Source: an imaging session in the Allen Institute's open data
# Inhibition in the visual cortex of a mouse that was failing its task

For an hour a young mouse watched flashing gratings and could earn water by licking when they turned. It let 93% of its chances pass. The inhibitory neurons of its primary visual cortex registered most of those turns anyway, but their visual responses were mostly small. Their largest signals were surges lasting seconds, about ten times the size of their average flash response, strongest near the cortical surface and usually tied to movement.

Two events pulled those surges apart from movement. After a drop of water the mouse moved briskly and the superficial cells stayed nearly quiet. When the flashes finally stopped, the same population rose as high as in a typical surge while the mouse sat still. In this animal, superficial inhibition seems to have followed an internal state that running only partly revealed.

## The circuit and the experiment

Other work divides cortical inhibitory neurons into a few families. Parvalbumin cells inhibit the bodies of excitatory neurons, and somatostatin cells inhibit their dendrites. VIP cells mainly inhibit other inhibitory cells, especially somatostatin cells, which inhibit them in return. Layer 1, just under the surface, holds further types that give long-lasting inhibition to the tips of excitatory dendrites (Abs et al., 2018, Neuron).

In this four-month-old male, the calcium indicator jGCaMP8s was targeted to all these families at once. Eight planes, each 400 µm wide and between 24 and 316 µm deep, were imaged about eleven times a second. They held 566 cell bodies, after discounting likely second sightings of the same cell. I call the 224 cells at 24–116 µm "upper", the 64 shallowest of these "layer 1", and the 211 at 246–316 µm "deep". The families cannot be told apart here, so every cell-type name given to a recorded cell is a guess. Signal sizes are in ΔF/F, the change in fluorescence relative to a cell's baseline.

A grating appeared for 0.25 s every 0.75 s, 4,797 times, and turned by 90° on 304 occasions. At this early training stage the mouse earned water on 20 of 277 opportunities. It also received 27 free drops, each paired with a change: five at the start and one after every ten consecutive misses. It licked in the rewarded window about as often after a change as after a repeat (7.6% against 6.2%). It was not wholly oblivious: allowed 1.5 s, it licked after 20% of changes and 12% of repeats. It also licked within a second of every free drop. No pupil or eye measurements were available, so arousal can only be inferred.

## Surges grow more frequent as the mouse stops licking

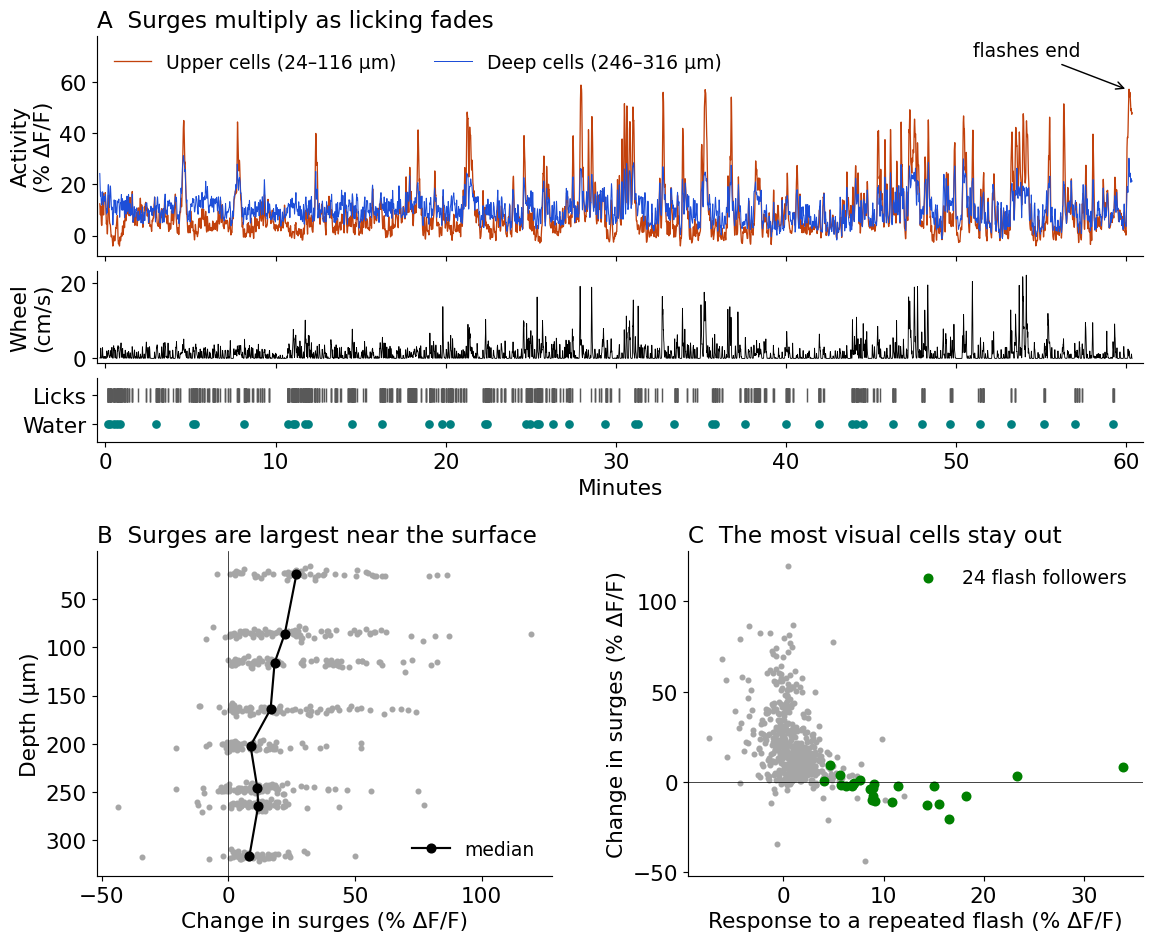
Sixty times during the task, the population's mean activity climbed well above its usual range for more than two seconds. These surges lasted a median of 5.9 s and filled 11% of the hour. They raised 85% of the cells and lowered only 16 cells. The median rise was 27% ΔF/F in layer 1 and 11% in the deep cells.

The four quarters of the hour contained 3, 14, 17 and 26 surges, while licks fell from 471 to 426, 234 and 85. Fifty of the sixty surges contained no lick at all, against about forty expected by chance. The mouse ran more as time passed, and population activity followed wheel speed with a correlation of 0.65 and a lag of up to a second. Yet in twenty surges the mouse only shuffled, never sustaining 5 cm/s forward. Stray light from the neuropil, the mesh of fibres around each cell, does not explain the surges: with all of it subtracted, 83% of cells still rose.

Locomotion is known to raise activity in all the main inhibitory families during visual stimulation (Pakan et al., 2016, eLife). The subtypes most active in arousal tend to have more axon in layer 1 and fewer inhibitory acetylcholine receptors (Bugeon et al., 2022, Nature). A wave of acetylcholine or noradrenaline is therefore a plausible driver, though neither was measured. Here this apparent arousal grew as the mouse withdrew from the task, although the two were linked mainly by their slow trends over the hour. It may reflect restlessness more than attention.

## The most visual cells stay out of the surges

Most cells responded only faintly to a repeated flash. Just 24, or 4%, gave a mean response larger than half their flash-to-flash variability. These "flash followers" averaged 11% ΔF/F. Twenty-two lay at 164 µm or deeper, and none lay in layer 1. The best, in the deepest plane, averaged 34% ΔF/F and rose on 96% of 3,577 repeats.

This small group supplied 11 of the 16 cells that surges suppressed, although four followers did rise. Their flash response was 11.7% ΔF/F at rest and 11.2% during ordinary movement, but fell to 9.3% in surges. Across the whole population, cells with stronger flash responses joined surges less (rank correlation −0.42). The trend also held among cells at similar depths.

Somatostatin cells respond strongly to large gratings (Bugeon et al., 2022), and their contrast preferences are complementary to those of VIP cells (Millman et al., 2020, eLife). My guess is that the followers are largely somatostatin cells, held down during surges by VIP cells. Against this, running usually enhances somatostatin responses to large stimuli, so some followers may be parvalbumin cells.

## Water uncouples the upper cells from movement

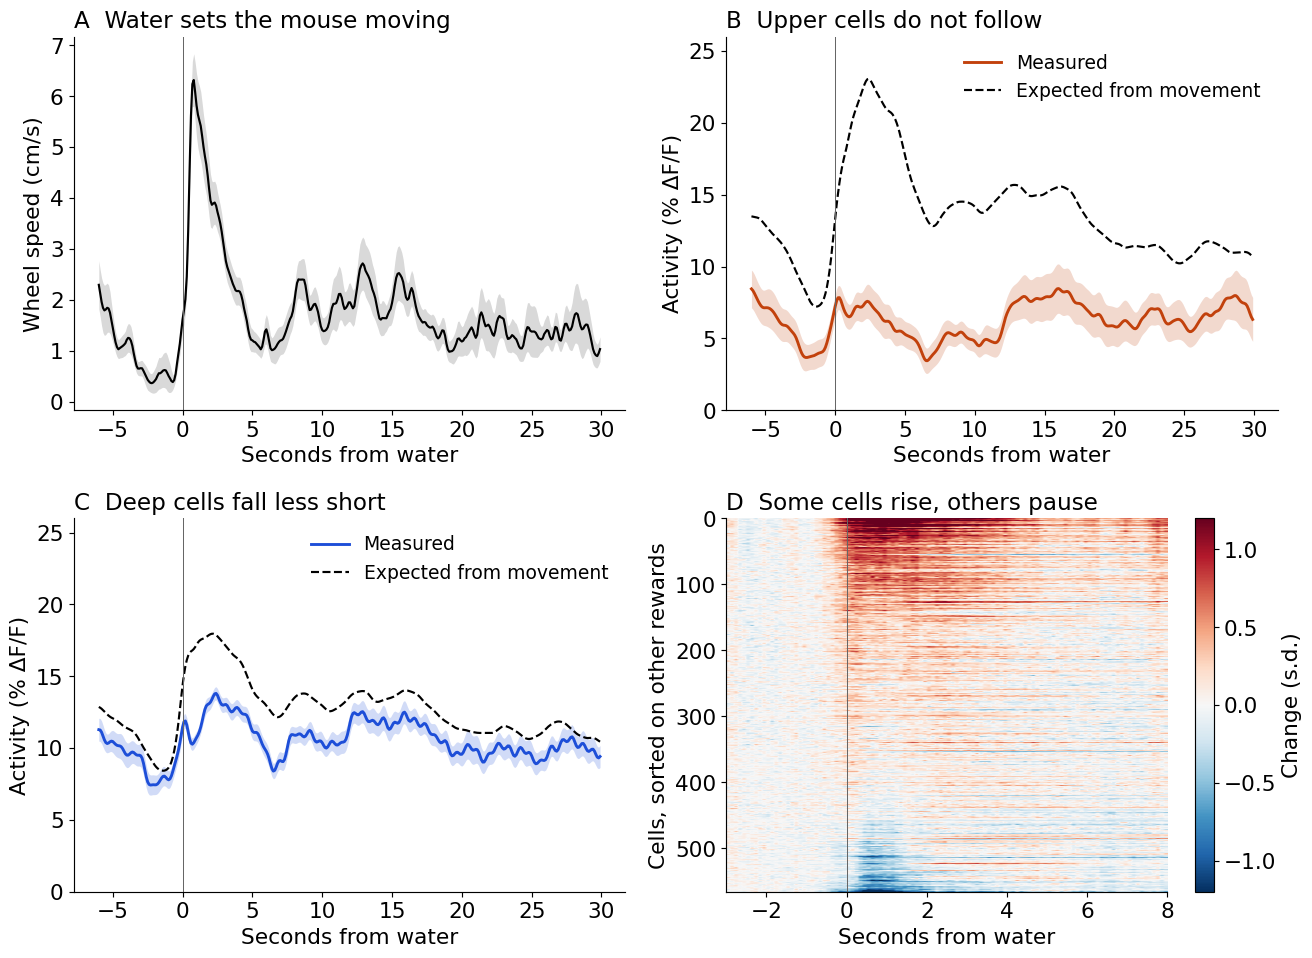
Each drop of water tended to set the mouse moving, with mean wheel speed peaking near 6 cm/s. At other times, wheel movement and time in the session predicted about half the variance of upper-cell activity. On that basis the upper cells should have reached 22% ΔF/F between one and four seconds after water. They reached 7%, falling short after 45 of the 47 drops. Deep cells came closer, at 13% against an expected 17%.

The shortfall followed free drops (25 of 27) as well as earned ones (20 of 20). After isolated drops it remained detectable for about 15 s, although the first bout of licking typically ended after about two. It lingers longer in the overall average, where drops often came in clusters. No surge began in the 10 s after water, where chance would give about seven. Bouts of licking that brought no water had little such effect, but they typically held two licks against thirteen, so water and sustained licking cannot be separated.

There are two cautions. The upper cells were already about 5 points below expectation before the water came, a gap that then widened to 15, so part of the effect belongs to a state that preceded reward. Also, a direct comparison with equally fast bouts of lick-free movement gave a somewhat smaller contrast: a rise of 3% ΔF/F after water against 10–13% without it. That difference was reliable for all drops together, but not consistently for free drops alone.

The modest average hides a sharp division. In the first two seconds, 51% of cells rose at least slightly and 13% fell. Only 71 cells exceeded their response to comparable movement; 48 of these were deep and none was in layer 1. The flash followers rose by about 12% ΔF/F, against 2% with movement alone and 4% after a missed change. Two cells in the deepest plane dimmed by 20% and 29% ΔF/F after nearly every drop, while the neuropil around them brightened. The pattern across cells was highly repeatable between alternate drops (correlation 0.92). It resembled the pattern for dry licking (0.78) more than that for lick-free movement (0.42), so this fast division probably reflects the act of licking. A small vertical shift of the brain may contribute, since the upper of two profiles at the same position in adjacent planes tended to brighten more. However, such pairs mostly changed together, whereas a shift alone would drive them oppositely.

The quiet of the upper cells is unexpected, because reward activates most VIP cells across the cortex of mice learning an auditory task (Szadai et al., 2022, eLife). VIP cells are only part of this population, so the two results need not conflict. One guess is that water briefly calms a restless animal and withdraws the drive behind the surges. Another is that the deep cells recruited by drinking inhibit the cells above them, though their activation is too brief to explain all 15 s.

## Missed changes still reach the inhibitory network

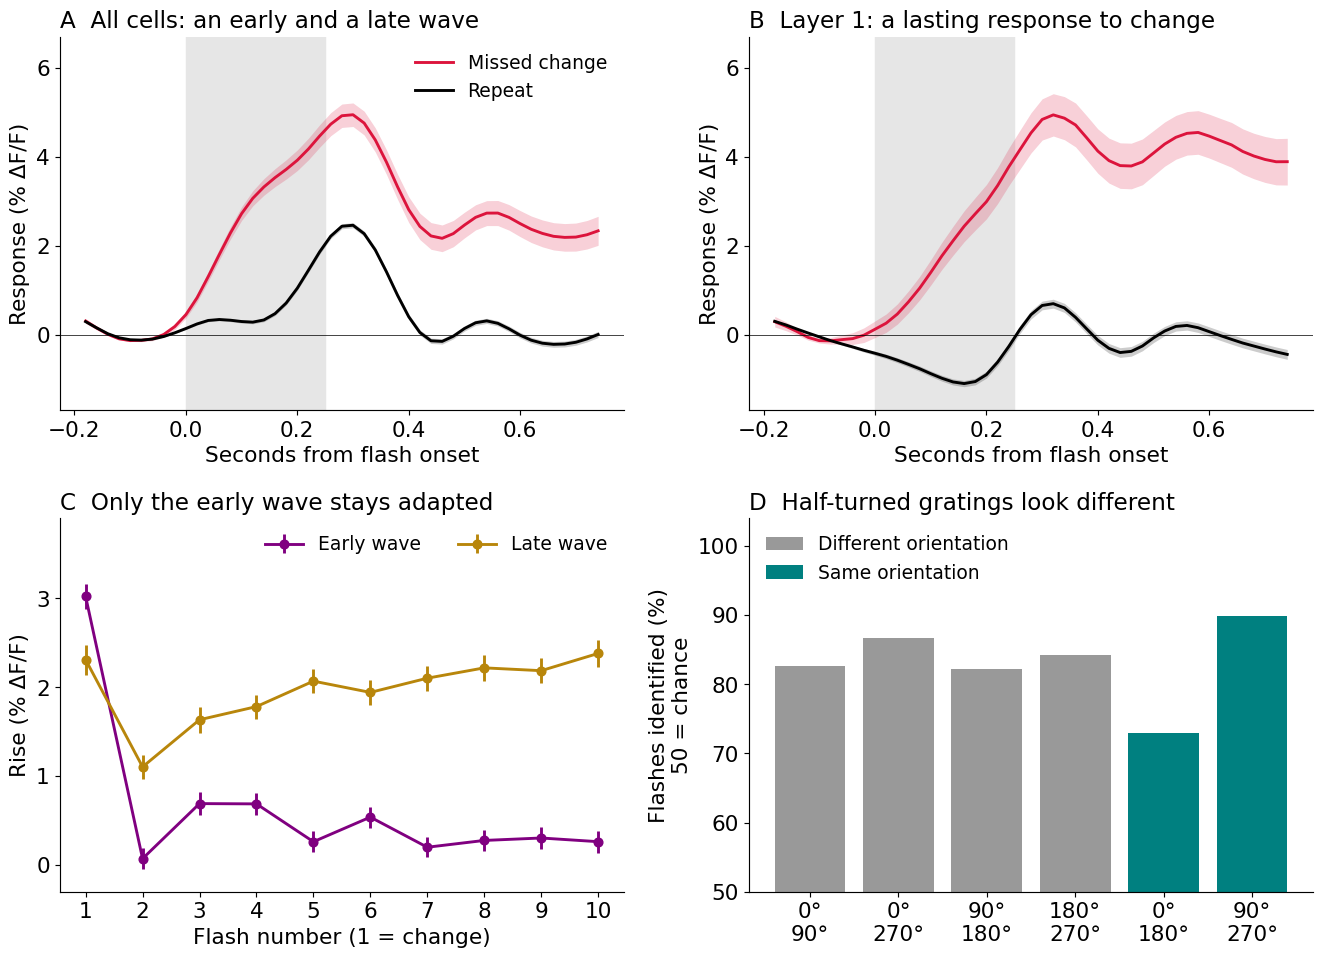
A changed grating evoked an early wave of activity, measured about 0.1 s after onset, that repeats barely produced. It averaged 3.0% ΔF/F for changes and 0.3% from the fifth flash onward, and it had already collapsed by the second flash. Half the cells (290) had a reliably larger early response to missed changes than to repeats, and none had a smaller one. With the neuropil fully subtracted, 152 cells still favoured changes and two favoured repeats.

The signal was good enough to do the task. On held-out trials, the population's first half-second of activity identified 87% of the missed changes while mistaking only 5% of repeats. It worked equally well when the mouse was still. The early wave was no weaker in the last quarter of the hour than in the first, and was not reliably larger before the 20 rewarded responses (3.6% against 3.0%).

Layer 1 treated new and repeated gratings in opposite ways. During repeats, 58% of its cells dipped, mainly when the mouse was at rest, against 27% of deep cells. After a change, layer 1 rose slowly and stayed up through the blank interval, about 4.2% ΔF/F above its level after repeats, compared with about 2% at other depths. Part of this accompanied movement, but 2.7% remained when the mouse was still.

The simplest mechanism is adaptation of the excitatory inputs carrying each grating, so that a new grating arrives through rested synapses. That requires no learned expectation. The mouse's failure therefore probably lay in turning an available signal into a timely lick, for want of either skill or motivation, although a signal that an observer can read is not necessarily one the brain uses.

## Repetition spares a late wave

Once the early wave had adapted, what remained was a sharp peak 0.3 s after onset, just after the grating vanished. This late wave appeared in 74% of cells, or 53% with the neuropil fully subtracted. It added 2.3% ΔF/F on a change, dipped to 1.1% on the next flash, and then recovered to 2.5% over long runs of repeats. For most of the hour, then, the typical inhibitory cell peaked after the stimulus had gone.

The wave started rising before the grating disappeared, so it is unlikely to be purely a response to offset. A small echo followed at about 0.55 s and was two and a half times larger at rest than during movement. The spacing of the peaks corresponds to about 4 Hz. Familiar stimuli are known to evoke oscillations near 5 Hz in mouse visual cortex (Gao et al., 2021, Journal of Neuroscience), and the late wave may be a related rebound. Because every flash lasted a quarter of a second, a rhythm and an offset response would coincide here, and this session cannot separate them.

## The cells distinguish gratings of the same orientation, and carry a trace of them

The four gratings were set at 0°, 90°, 180° and 270°. A stationary grating turned by 180° keeps its orientation and should differ only in where its bars fall. Inhibitory cells that pool many neighbours might be expected to ignore this. Instead, single flashes at 90° and 270° could be told apart 90% of the time, at least as well as any perpendicular pair (82–87%). A quarter of the cells (147) distinguished them, and 141 did so with the neuropil fully subtracted. The 0° and 180° pair was less distinct, at 73%. A trace of screen light reached the microscope and differed between these two gratings, but with it and the neuropil subtracted, accuracy was still 72% and about 35 cells distinguished them.

The difference also shaped later responses. Every change returned to the orientation last seen about ten seconds earlier, either as the identical grating or as its half-turned twin. The early wave was 2.6% ΔF/F for the identical grating and 3.4% for the twin. This modest effect (p = 0.006) appeared in both halves of the session and survived allowance for movement. It came almost entirely from the 90° and 270° pair, the one the cells separated well.

Both results would follow if these cells receive inputs sensitive to local light and dark, and if those inputs take ten seconds or more to recover from adaptation. Consistent with this, the neuropil's preference between 90° and 270° shifted gradually across the imaged patch, as a map of visual space would predict, though the cell bodies showed no clear gradient. The stimulus images were unavailable, so the account in terms of bar position remains an inference.

## When the flashes stop, the population surges without movement

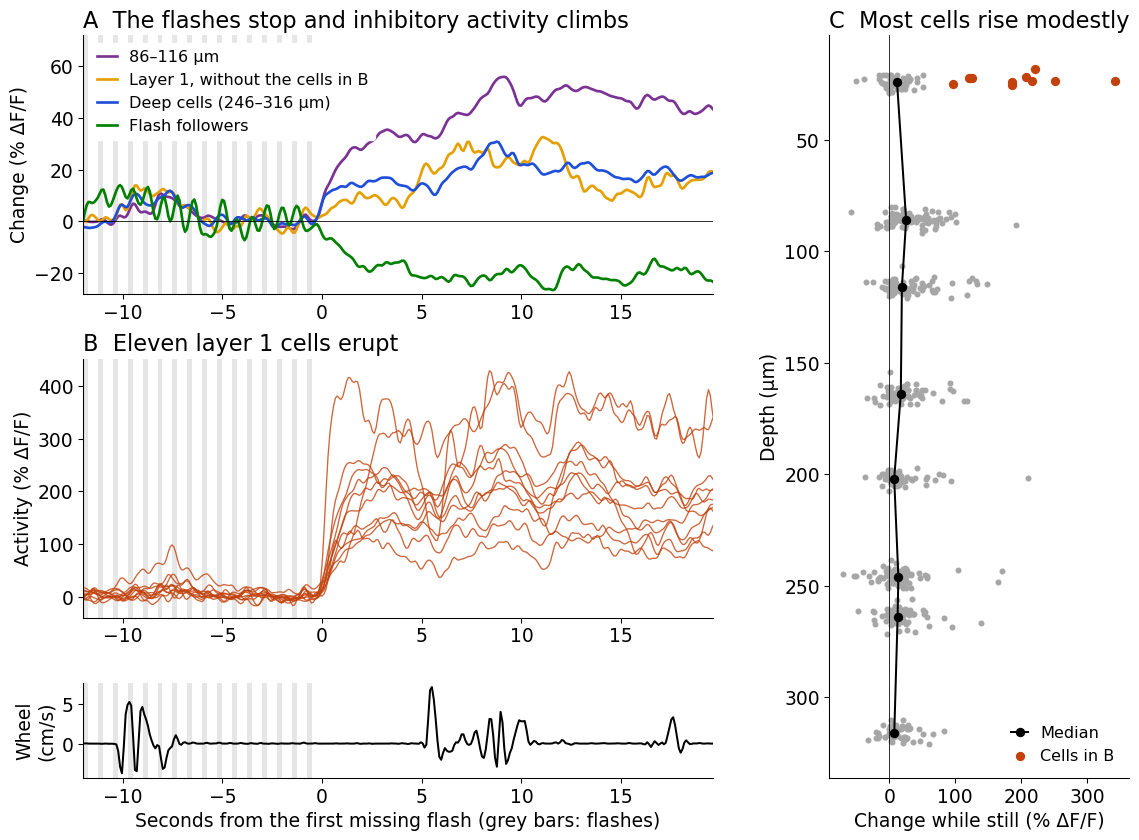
Imaging continued for 20 s after the last flash. For the first five of those seconds the mouse neither turned the wheel nor licked, yet mean activity rose by 24% ΔF/F. The largest rise in any equally long still period of the task was 5%. The median cell rose by 23% at 86–116 µm and by 12% in both layer 1 and the deep planes, while 17 of the 24 flash followers fell. The mouse then shuffled, and the population climbed further and stayed high until the recording ended. In this short stretch 124 cells reached their highest level of the entire session, nearly all of them after movement had resumed.

Layer 1 split in two. Eleven of its 64 cells had spent most of the hour near baseline, apart from bursts during surges. Now, with the mouse still, they rose by 96–343% ΔF/F and stayed active, supplying four-fifths of the layer's mean rise of 40%. The other 53 averaged only 9%. At other depths, about 4% of cells made comparable leaps. More broadly, the cells that rose most tended to be those that surged most (rank correlation 0.49).

In trained mice, familiar images suppress VIP cells, which ramp up when an expected image is omitted (Garrett et al., 2020, eLife). A similar release could be at work here: each flash drives the followers, the followers restrain the upper cells, and the restraint lifts when the flashes end. In support, 72% of cells were also more active in the 20 s before the first flash than early in the task, in a similar pattern (0.52), though early fading of the indicator could contribute.

Release cannot be the whole account, however. The rise before the task was much smaller, and seven of the eleven extreme layer 1 cells were nearly quiet then. The deep cells also began climbing slightly before the missing flash was due, close to the moment the task ended. An unrecorded change in the screen or a sound from the apparatus could have startled the mouse. This happened once, and its cause is open.

## What this session suggests

In this one mouse, a small and mostly deep group of inhibitory cells followed the flashes faithfully. A much larger group, most strongly modulated near the surface, registered changes but was dominated by slow shifts of state. Those shifts usually came with movement, were largely absent after water, and once arose with the wheel at rest. If the upper cells include the expected VIP and layer 1 types, then the inhibition reaching excitatory dendrites was being rearranged from one moment to the next according to what the animal was doing, even while it made little use of the gratings. Testing that would take identified cell types, a view of the pupil, and repeated pauses in the flashes.

